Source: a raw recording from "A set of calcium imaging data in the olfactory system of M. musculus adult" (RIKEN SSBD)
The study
In vivo two-photon GCaMP imaging of sensory neurons, their axon terminals in the olfactory bulb, and mitral/tufted cells, comparing activity during nasal airflow and during odors at several dilutions.

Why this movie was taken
It is one trial of a concentration series that also includes octylamine 1:300 and 1:100, 'Pna' (probably phenethylamine) 1:100 and a blank. Here the odor is octylamine 1:2700 (from the file label), the most dilute octylamine listed. The mouse is alive and tracheotomized, with artificial sniffing, one cycle per 0.6 s (inferred). GCaMP3 reports calcium in mitral/tufted cells, inferred to be their dendrites in glomeruli. Both panels show the same 509 x 24 µm strip, 0.66 µm per pixel. Top: fluorescence in gray, fixed contrast. Bottom: dF/F against the mean of 48-53 s, blurred by 4 µm: black no change, red +30%, yellow +80%, white +150% or more, blue -25%, cyan -50%. There are 207 frames, 0.106 s apart, each the mean of 3 scans, from 48.0 to 69.8 s of a 73 s recording. Stimulus times were not recorded; odor onset near 55 s is inferred from sampled trials of the series. No motion or bleaching correction; detector offset not subtracted. The recording was not chosen for its content and may be uneventful.

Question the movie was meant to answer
Does calcium signal in the strip change during the trial at this odor dilution, and if so where, when and in which direction?

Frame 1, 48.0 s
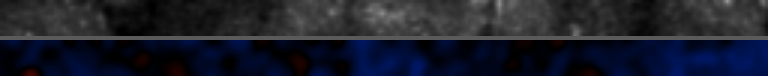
Mitral and tufted cells are the output neurons of the olfactory bulb. Each typically sends its apical dendrite into one glomerulus, where axons of sensory neurons sharing a single odorant receptor release glutamate onto it. Excitation admits calcium, and GCaMP3 brightens; local interneurons release GABA and dopamine, which can hold the same tufts down. A glomerulus can therefore respond to an odor with a calcium rise, a fall or nothing. Artificial sniffing adds its own drive, because airflow alone can activate some sensory neurons. The trial asks whether very dilute octylamine, an amine, recruits or suppresses any glomeruli here.

The tissue is now in its pre-odor state, with airflow presumably running. Broad patches of brighter, finely mottled GCaMP3 signal, probably dendritic tufts of several neighboring glomeruli, are separated by dimmer gaps that may be periglomerular zones or vessels. Resting brightness reflects indicator expression as well as calcium, so brighter patches need not be more active. Calcium sits close to its baseline mean, slightly below it in a central glomerular patch and toward one end of the strip. That could be a low phase of sniff-coupled or spontaneous activity, but one frame cannot separate this from slight tissue movement or noise.

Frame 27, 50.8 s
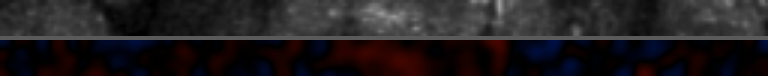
The mitral and tufted cell tufts are already pulsing with the sniff before odor. Averaged over a patch, GCaMP3 in the central tufts and at both ends crests 5-9% above baseline at about 48.2, 48.8-49.0, 49.5, 50.1 and 50.6 s and falls 4-8% below it in between, a 0.6 s cycle that matches the artificial sniff. The low at 48.0 s was therefore one sniff trough, not a lasting suppression.

The pulses follow the brighter patches, and the patches do not share them equally: the central tufts and both ends swing together, while the patch between the large dim zone and the central tufts barely moves and the patch beyond the thin bright structure shows no clear pulse. That favors glomerulus-specific calcium, probably driven by airflow acting on mechanosensitive sensory neurons, as proposed in other work (PMC8007577), or by traces of ambient odor. The tissue shifts sideways by well under a micrometer, too little to explain the swings, although small sniff-linked focus changes remain possible. An octylamine response must exceed this background.

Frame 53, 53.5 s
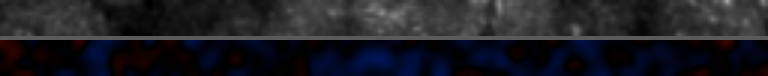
The mitral and tufted cell tufts keep following the 0.6 s sniff around a steady baseline, with no lasting rise or fall. GCaMP3 in the central patch and at both ends crests 5-10% above baseline at about 51.3, 51.8, 52.4 and 53.1 s and dips 4-8% below it between crests; at 53.5 s the central tufts are climbing out of a trough.

The patch beyond the thin bright structure behaves differently. It is nearly flat, apart from a brief rise of about 6% at 51.4-51.6 s while its neighbors fall, and its faint rhythm trails the central one by about 0.2 s, a third of a cycle. Such a difference argues against a uniform brightness change; in other work, glomeruli differ in the timing of their inhalation-linked input (PMC8059884). Dimmer zones also pulse weakly, by 1-3%, which could be out-of-focus light, sparse dendrites or slight sniff-linked focus change. The rhythm tells us that airflow reaches the nose and that these glomeruli carry a sniff-locked drive without odor.

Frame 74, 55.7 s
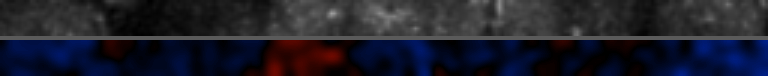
One glomerulus has probably begun to receive odor-driven input. At 55.7 s, the mitral and tufted cell tufts between the large dim zone and the brightest central patch rise about 7% above baseline on average, locally 12%, while most neighboring tufts sit in a sniff trough about 4-6% below it. The rise stops near this patch's own edges and spans about 55 µm, a plausible glomerular width. Whole-field movement or uniform brightness change explains that poorly. Its timing fits the inferred odor onset near 55 s, so receptors sensitive to dilute octylamine may be driving these tufts; in other work, receptors of the TAAR family are the most sensitive amine detectors in the dorsal bulb (PMC6056506).

One frame is not yet a response: the tufts at the end beyond the later-lying bright patches rose about 9% at 54.2 s, then fell. Yet this patch had followed the sniff by only 1-2% before, so a shifted sniff phase of its usual airflow input is a weaker explanation.

Elsewhere, the central tufts and both ends keep pulsing every 0.6 s, cresting near 53.6, 54.2, 54.9 and 55.4 s without growing.

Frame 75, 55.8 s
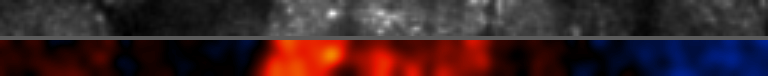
The tufts of mitral and tufted cells in at least one glomerulus are now strongly excited, and this looks like the first odor response. Within about 0.1 s, GCaMP3 in the patch that led at 55.7 s climbs from about 7% to 35% above baseline, locally near 50%, well past the pre-odor swings of up to 10%. The brightest central tufts follow, going from about 4% below baseline to 25% above it, up to the thin bright structure.

So steep a rise fits many sensory axons releasing glutamate together early in one sniff. The leading glomerulus may receive more sensitive receptors, which reach threshold sooner. An earlier airflow phase is less likely, because its faint rhythm before odor ran in step with the central tufts. The central region is about 90 µm wide and unevenly active, so it may be one large glomerulus or more than one.

Tufts at the end beyond the large dim zone return slightly above baseline, while those at the opposite end stay about 9% below, which could be a sniff trough or suppression. This regional difference argues against a uniform brightness change. Whether the response persists is still open.

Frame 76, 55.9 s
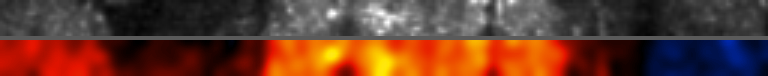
Excitation is appearing glomerulus by glomerulus, so the odor probably recruits several sets of mitral and tufted cells at staggered latencies within one sniff. The tufts just beyond the thin bright structure jump from about 4% to 45% above baseline in one 0.1 s frame. The brightest central tufts overtake the early leader, averaging 65% and locally reaching about 80%, while the leader rises more slowly to about 50%. Early onset therefore does not predict the largest response.

The late patch's faint airflow rhythm trailed the central one before odor, so its delay may reflect its own sniff phase. Weaker sensory input that reaches threshold later is another possibility, as is excitation passed between glomeruli.

Tufts at the end beyond the large dim zone reach about 25%, well beyond their earlier swings. Those at the opposite end stay about 7% below baseline although they stood near it one sniff earlier, which hints at suppression; the next cycle should help decide. The large dim zone rises about 7%. Out-of-focus light could contribute, but this zone responds strongly to 'Pna' in another trial of the series while the central patches barely do, so it also holds responsive dendrites of its own.

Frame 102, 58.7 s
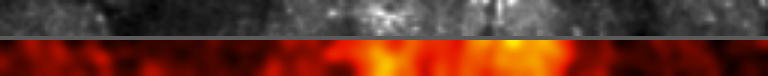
The odor response persists for several sniffs, and each glomerulus follows its own time course. GCaMP3 crests with every 0.6 s sniff, and the second odor sniff adds to the first: at 56.6 s the brightest central tufts average about 110% above baseline and the late patch about 125%. Later crests hold at 100-105% in the central tufts, while the late patch slips to about 100% by 58.4 s. Because the late patch becomes the strongest responder, weak input is unlikely to explain its delay.

Tufts in the early leader peak near 75% at 56.5 s, and their crests then shrink sniff by sniff to about 45% at 58.3 s. Their troughs shrink too, from about 46% to 20%, so drive really is weakening. Receptor adaptation, presynaptic inhibition of axon terminals or local inhibition could produce this. The overall drop at 58.7 s is a sniff trough.

The end beyond the late patch lies 6-10% below baseline from 55.8 to 56.5 s, without its usual sniff crest, and dips again to 5% at 57.0 s before cresting near 20% by 58.6 s. Transient suppression fits better than a trough; in other work, suppressed tufts usually also receive less glutamate (PMC8059884), so lost input is as plausible as inhibition.

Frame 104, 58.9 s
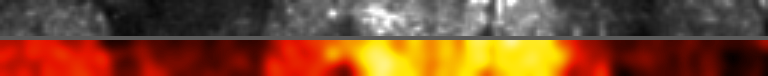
The mitral and tufted cells are being driven again by a fresh sniff, and the glomeruli fire in the same order as at odor onset. The early leader's tufts rise first, from about 20% to 35% above baseline by 58.8 s, while the late patch beyond the thin bright structure is still slipping from 57% to 50%. The brightest central tufts start climbing then and reach about 95% by 58.9 s, when the late patch has jumped to about 83%. The end beyond the large dim zone also rises late, to about 30%; the opposite end stays near baseline.

This sequence returns about 3.0 s after the first, five sniff cycles, so the stagger belongs to each odor-laden sniff rather than being a one-time difference in reaching threshold or a slow spread. It is not simply the airflow phase carried over, because the leader's faint rhythm before odor was in step with the central tufts. Faster sensory input to the leader is more plausible.

The leader's crest is now less than half its early 75%, continuing its steady weakening, so adaptation or presynaptic inhibition remains plausible there, while the central tufts still respond nearly fully.

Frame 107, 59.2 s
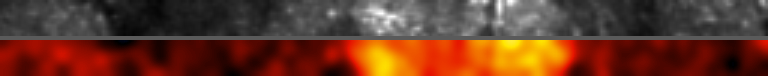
The glomeruli are leaving the excited phase of this sniff in roughly the order they entered it. GCaMP3 in the early leader's tufts falls first and steadily, from about 35% above baseline at its crest to 13% by 59.2 s. The brightest central tufts crest near 100% at 59.0 s and fall to about 63%; the late patch beyond the thin bright structure also crests at 59.0 s, near 95%, and drops to about 64%. This supports an odor-driven phase offset between glomeruli, with sensory input probably fading as airflow reverses or pauses.

The tufts between the brightest core and the thin structure fall from about 70% to 40%, nearly the same fraction and at the same time as the core. They may simply be weaker-responding parts of one 90 µm glomerulus. Incomplete recovery suggests that firing persists between sniffs, or that calcium clearance and GCaMP3 are too slow to reset.

The end beyond the large dim zone falls from about 35% to 18%. The opposite end crests late, at about 18%, so its earlier suppression is not evident in this cycle.

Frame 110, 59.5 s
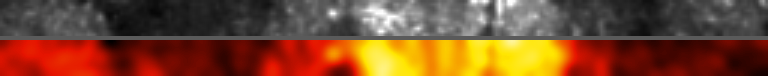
The next sniff re-excites the mitral and tufted cells, again in the same order. The early leader's tufts begin rising at 59.3 s, while the central and late tufts are still falling, and reach about 30% above baseline by 59.4 s. The brightest central tufts recover from about 50% to 75% at 59.4 s and 93% at 59.5 s; the late patch is still near 50% at 59.4 s and jumps to about 82%.

The leader's two rises are about 0.6 s apart in successive cycles, directly showing sniff locking. The order among glomeruli is repeatable, though its origin, in receptors, airflow or local circuits, remains unknown.

The leader's crest slips again, from about 35% to 31%, so its weakening is slowing but has not clearly stopped, consistent with adaptation or presynaptic inhibition. Late-patch crests are also lower than in the first odor sniffs, whereas central ones have fallen little. Central tufts start each rise from well above baseline, so activity or calcium carries over between sniffs. The end beyond the large dim zone rises late to about 29%; the opposite end falls to about 2% and recovers to 10%, a sniff trough rather than inhibition.

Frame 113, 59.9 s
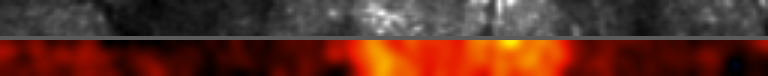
The mitral and tufted cells are leaving another sniff's excitation, and the glomeruli shut off in the order they switched on. GCaMP3 in the early leader's tufts falls from about 30% above baseline to 20% by 59.6 s and 14% by 59.7 s, while the brightest central tufts and the late patch still hold near 85-90% at 59.6 s. Those two drop only from 59.7 s, reaching roughly 50-55% by 59.9 s; the tufts between them sink to about 35%, the same fraction of their own crest. This repeats the previous decline one cycle later, so offset timing is also sniff-locked, probably because sensory glutamate release fades at a different phase in each glomerulus.

The strong responders lose about 40% of their signal in about 0.25 s, suggesting that drive falls sharply. Decay this fast could still leave calcium signal before the next sniff, so persistent firing is not required.

The end beyond the large dim zone falls late, from 31% to 14%. The opposite end crests at about 17%, then falls to 8%, without sustained suppression.

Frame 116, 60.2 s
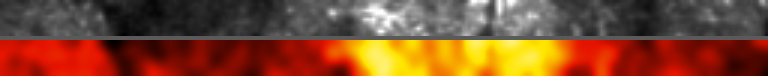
A third consecutive sniff re-excites the mitral and tufted cells, so the dilute odor still drives them about 5 s after the inferred onset. The early leader's tufts rise first, at 60.0 s, while the late patch beyond the thin bright structure is still falling to about 37% above baseline. By 60.2 s the brightest central tufts reach about 93% and the late patch about 80%; the leader crests at only 27%. The leader's crest is now about a third of its first-second peak. The late patch has lost about a third of its early 125%, and the central tufts only about a seventh. Adaptation or presynaptic inhibition could act on each glomerulus to a different degree.

The dimmer zone beyond the late patch rises from about 10% to 20-35%, most strongly along a narrow streak. An active dendrite there is possible; out-of-focus light or a slight focus shift could contribute.

The end beyond the large dim zone rises to about 28%. The opposite end touches baseline at 60.0 s and recovers to about 16%, repeating its dip one sniff earlier. A sniff-locked trough fits better than sustained inhibition.

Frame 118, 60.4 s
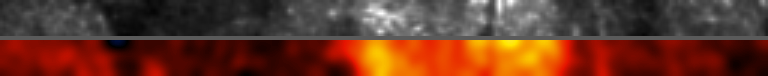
The mitral and tufted cells are coming off a third closely followed sniff, again with the early leader first. GCaMP3 in the leader's tufts falls from about 23% above baseline to 17% at 60.3 s and 11% by 60.4 s. The brightest central core dims from about 93% to 81% and then 62%, and the late patch beyond the thin bright structure from 80% to 74% and then 58%. Fading sensory glutamate release at glomerulus-specific phases still fits best.

The tufts between core and thin structure decline from about 66% to 56% to 41%, the same fractions of their crest as in the core. Their timing therefore gives no reason to place them in another glomerulus; they probably share the core's input and respond less.

The dimmer zone beyond the late patch falls, its streak from about 36% to 22%, so its rise was transient. That makes a lasting focus shift unlikely, but dendritic activity, out-of-focus light and sniff-linked movement remain possible.

Both ends also decline, to about 18% beyond the large dim zone and 10% at the opposite end, without suppression.

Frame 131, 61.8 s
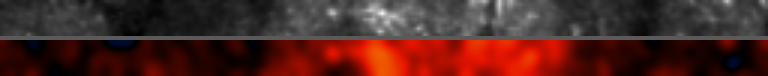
The mitral and tufted cells go through two more sniffs and finish on the way out of a trough, with odor-evoked excitation still present about 6.5 s after the inferred onset. GCaMP3 in the brightest central core returns to about 90% above baseline at both 60.8 and 61.3 s. The late patch beyond the thin bright structure reaches only 82% and then 72%, so its drive keeps weakening while the core's hardly does. Glomerulus-specific adaptation or presynaptic inhibition could explain that difference.

At 60.6 s the early leader's tufts have already risen to 24% while the late patch drops to about 38%, keeping their phase offset. By 61.8 s, two sniff cycles later, the core reads about 40% instead of roughly 55-60%, the late patch 28% instead of 38%, and the end beyond the large dim zone about 4% instead of 10%. Drive is probably beginning to wane, although a slight phase difference could contribute.

The end beyond the large dim zone swings between about 28% and 4%, its troughs deepening. The opposite end touches baseline at 60.6 s and 61.1 s and rises to 12-16% between and after these dips, sniff-locked troughs rather than sustained inhibition.

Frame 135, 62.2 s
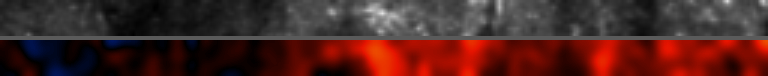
Odor-evoked excitation has begun to fail in some glomeruli while others still answer the sniff. The early leader's tufts rise first, to about 27% above baseline at 61.9 s, as strongly as in recent sniffs, and the brightest core crests near 63% at 62.0 s, down from about 90%. The late patch beyond the thin bright structure should follow, but it stays at 24-28% and then falls to 12% by 62.2 s. The end beyond the large dim zone fails too: it crests at only 8%, against about 26% one sniff earlier, and then slips to baseline.

Odor is probably leaving the nose, and the glomeruli that normally respond late in the sniff lose their drive first; local inhibition or adaptation could also contribute.

The opposite end, suppressed at odor onset, does the reverse. It rises to about 28% at 62.0-62.1 s, more than its earlier odor-period crests of up to 20%. Release from suppression, or input that prefers the falling odor, would fit. The narrow streak beyond the late patch climbs to 35% while that patch dims, making out-of-focus light from it unlikely and an active dendrite more plausible.

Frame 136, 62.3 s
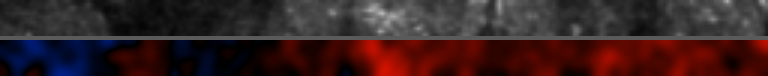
The mitral and tufted cells are losing their excitation across nearly all the active glomeruli, probably because the end of a sniff now coincides with fading odor drive. In 0.1 s, GCaMP3 in the brightest core falls from about 33% to 19% above baseline, below the 45-60% it kept in earlier sniff troughs. The tufts between the core and the thin bright structure fall from about 21% to 12%, and the early leader from 10% to 5%. The core now follows the late patch, supporting waning drive, although only the next sniff can show whether it recovers.

The narrow streak and the end beyond the late patch also dim, from about 29% to 15% and 18% to 11%, as expected after their own sniff crest. The end beyond the large dim zone, which the odor had excited, sinks to about 5% below baseline, so it is losing drive rather than merely passing through a trough like its recent positive ones.

The fall is no faster than the core's ordinary loss after each sniff, so GCaMP3 can follow it and no tissue movement need be invoked.

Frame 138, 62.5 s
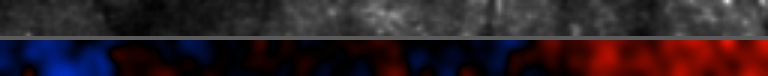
Odor-driven excitation has nearly ended in the central glomeruli, while other mitral and tufted cells still respond. GCaMP3 in the brightest core falls from about 19% above baseline to 10%, then to 3%, far below the level it kept between earlier sniffs. The tufts between the core and the thin bright structure slip slightly below baseline. The early leader, due to start rising by now, stays at baseline.

At the end beyond the late patch, tufts instead turn upward again, from about 8% to 16%, and the narrow streak beyond the late patch brightens with them. Airflow therefore probably continues while octylamine leaves the nose, although the core's own rise may still be a frame away.

The end beyond the large dim zone sinks to about 8% below baseline. It was excited through the odor period, so this is an undershoot at odor offset; suppressed input or inhibition there, perhaps including the central undershoot, is plausible. These opposing changes rule out uniform dimming, but not tilt or a local focus shift.

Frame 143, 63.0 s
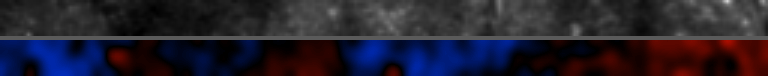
The octylamine response has ended in the central mitral and tufted cells: the brightest core passes the time when this sniff should excite it, around 62.6 s, without rising. GCaMP3 in the core and toward the thin bright structure instead sinks to about 9-11% below baseline by 63.0 s, locally 16%. Baseline includes sniff-driven activity, so this undershoot may reflect post-odor inhibition or weakened receptor input.

The end beyond the late patch still answers, cresting at about 29% at 62.6 s, locally near 40%, and decaying to 8%. Sniffing therefore continues, and the central silence is not lost airflow. This crest matches the one at 62.0 s and exceeds those during odor, possibly because odor-evoked suppression is lifting; excitation at odor offset would look similar.

The end beyond the large dim zone stays about 10% below baseline with hardly any sniff pulse, for most of a cycle, so a single trough explains it poorly. Tufts excited by odor a second earlier now fall below their airflow level, as in the core. The early leader rises to about 4% at 63.0 s, near its expected phase, probably from residual odor.

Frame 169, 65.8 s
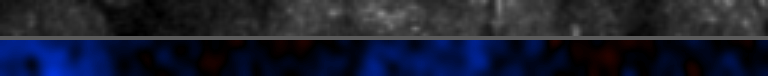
Sniffing continues to drive some mitral and tufted cells, while the glomeruli that octylamine excited stay depressed. At the end beyond the late patch, GCaMP3 crests every 0.6 s, at about 17% above baseline at 63.2 s, 15% at 63.8 s, 11% at 64.4 s, 9% at 65.0 s and 5% at 65.6 s. Its swing from crest to trough settles at the pre-odor size, so airflow has not stopped; only the raised average left from odor offset fades.

The early leader's tufts also pulse, at about 8%, 11%, 7% and 4%, and are quiet after 65.2 s. These pulses exceed its 1-2% airflow rhythm before odor and are absent from the blank trial, so residual octylamine acting on sensitive receptors is more plausible than airflow alone.

The central core lies 5-13% and the end beyond the large dim zone 10-14% below baseline. Their sniff pulses have shrunk too, to about a third of pre-odor size in the core and almost to nothing at that end. Weakened receptor input or lasting inhibition could cause both changes. The blank trial shows no such sag, which argues against bleaching; a slight focus shift may still contribute.

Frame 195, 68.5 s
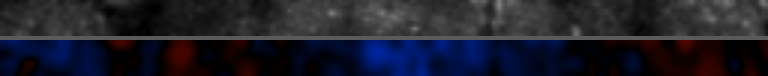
The mitral and tufted cell tufts remain at low activity, but the depressed end beyond the large dim zone is recovering while the central core is not. GCaMP3 at that end climbs slowly, its sniff crests rising from about 8% below baseline at 66.2 s to 6% at 67.4 s and 4% at 68.0 s, and its troughs from 13% to 10% below. Its sniff pulse is also returning, so receptor input is probably regaining strength, or inhibition is lifting. The core still averages about 10% below baseline, swinging between 6% and 14% below, probably from continuing inhibition or weak sensory input.

The end beyond the late patch pulses steadily every 0.6 s, cresting 2-6% above baseline near 66.2, 66.8, 67.4 and 68.0 s and dipping 4-7% below it between crests, the same rhythm as before odor. It shows that artificial sniffing reaches the nose throughout, so the low core is not a lack of airflow. The early leader drifts to about 3% below baseline without clear pulses, and no octylamine-like excitation returns.

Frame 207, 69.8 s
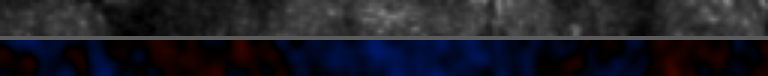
The mitral and tufted cells are still weakly driven by sniffing to the end. GCaMP3 at the end beyond the late patch crests 1-4% above baseline at 68.6, 69.2 and 69.8 s and dips 7-8% below at 69.0 and 69.6 s, matching the 0.6 s cycle. The late patch instead rises by about 4% at 69.4-69.5 s as its neighbors fall. Its airflow rhythm trails theirs, as before odor, although during odor it followed the core closely; airflow and odor therefore seem to drive this glomerulus at different sniff phases. This also argues against uniform brightness change.

The depressed end beyond the large dim zone now swings between about 2-3% and 8-10% below baseline. Crests and troughs both lie higher than two to four seconds ago, so its recovery is real though incomplete. The core swings with it but still averages about 10% below baseline, consistent with lingering inhibition or weakened input; focus drift could contribute, while bleaching is unlikely because the blank trial shows no comparable sag. No octylamine-like excitation returns: the strong, glomerulus-specific rise was confined to roughly 55.7-62.5 s.

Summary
Mitral and tufted cells collect sensory input in glomeruli, and local inhibition shapes their response. Before odor (48.0-55 s), tufts in the central core and at both ends pulsed by up to 10% around baseline with the 0.6 s sniff; the early leader and the late patch barely did. From 55.7 s, excitation recruited the leader, then the core, then the late patch beyond the thin structure. In the second odor sniff (56.5-56.6 s) they averaged about 75%, 110% and 125% above baseline. Each later sniff re-excited them in the same order, but crests fell unequally: by 61.3 s the core still reached about 90%, the late patch about 70% and the leader about 25%. In the last, weaker odor sniff (62.0 s), the late patch and the end beyond the large dim zone failed first; the core was at baseline by 62.5 s.

Afterward the core stayed about 10% below baseline. The end beyond the large dim zone, excited by odor, fell 10-14% below and then partly recovered. The end beyond the late patch, suppressed at onset, kept its sniff rhythm to the end, so airflow never stopped.

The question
Yes: calcium signal changes, mainly upward. The rise fills the central glomeruli from about 55.7 to 62.5 s, far above the pre-odor swings, with a smaller rise (up to 50%) at the end beyond the large dim zone and up to 30% in that zone itself. The series' blank trial shows no such rise, and both stronger octylamine trials repeat it in the same central glomeruli, so octylamine is very probably the cause although valve times are unrecorded. Two decreases also occur. The end beyond the late patch lies 6-10% below baseline and misses its sniff crest just after onset; similar dips in the stronger octylamine trials support this, but it is small and the same region drifts in the blank. After odor, the core and the end beyond the large dim zone undershoot. That sag is absent from the blank, which argues against bleaching, though slight focus change is not excluded.

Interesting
1. The sniff order is set by odor, not simply carried over from airflow. During odor the leader runs about 0.09 s ahead of the core and the late patch 0.04 s behind, with similar offsets at 1:300 and 1:100. With airflow before odor, the leader's faint rhythm was in step with the core and the late patch trailed by about 0.2 s. In other work, such latency differences are already present in the glutamate input (PMC8059884). The order is fairly certain, the cause unknown. Image axon terminals in the same glomeruli and vary sniff rate.

2. Glomeruli weaken by different rules. The late patch falls by about 40% here but by about 60% and 80% at 1:300 and 1:100, as adaptation at higher concentration would predict; in other work, habituation is mainly peripheral (PMC4585128). The leader does the opposite, falling most at this dilution, which simple concentration-driven adaptation does not explain. One trial per dilution, so order effects are possible; repeat in random order.

3. The end beyond the late patch is suppressed at onset, then crests near 28-29% at 62.0 and 62.6 s as central excitation fails. Release from inhibition, rebound, or a glomerulus excited at odor offset would look alike; lost glutamate input could cause the initial dip. Moderately sure of the pattern, unsure of the mechanism. Record valve times, image glutamate, and test GABA-receptor blockers.

4. The undershoot comes with smaller sniff pulses: in the core about a third of their pre-odor size, and at the end beyond the large dim zone nearly gone before returning. Depressed receptor input or lasting inhibition could do this. Moderate confidence; record longer, with a calcium-insensitive reference dye, and compare axon terminals with mitral/tufted tufts.

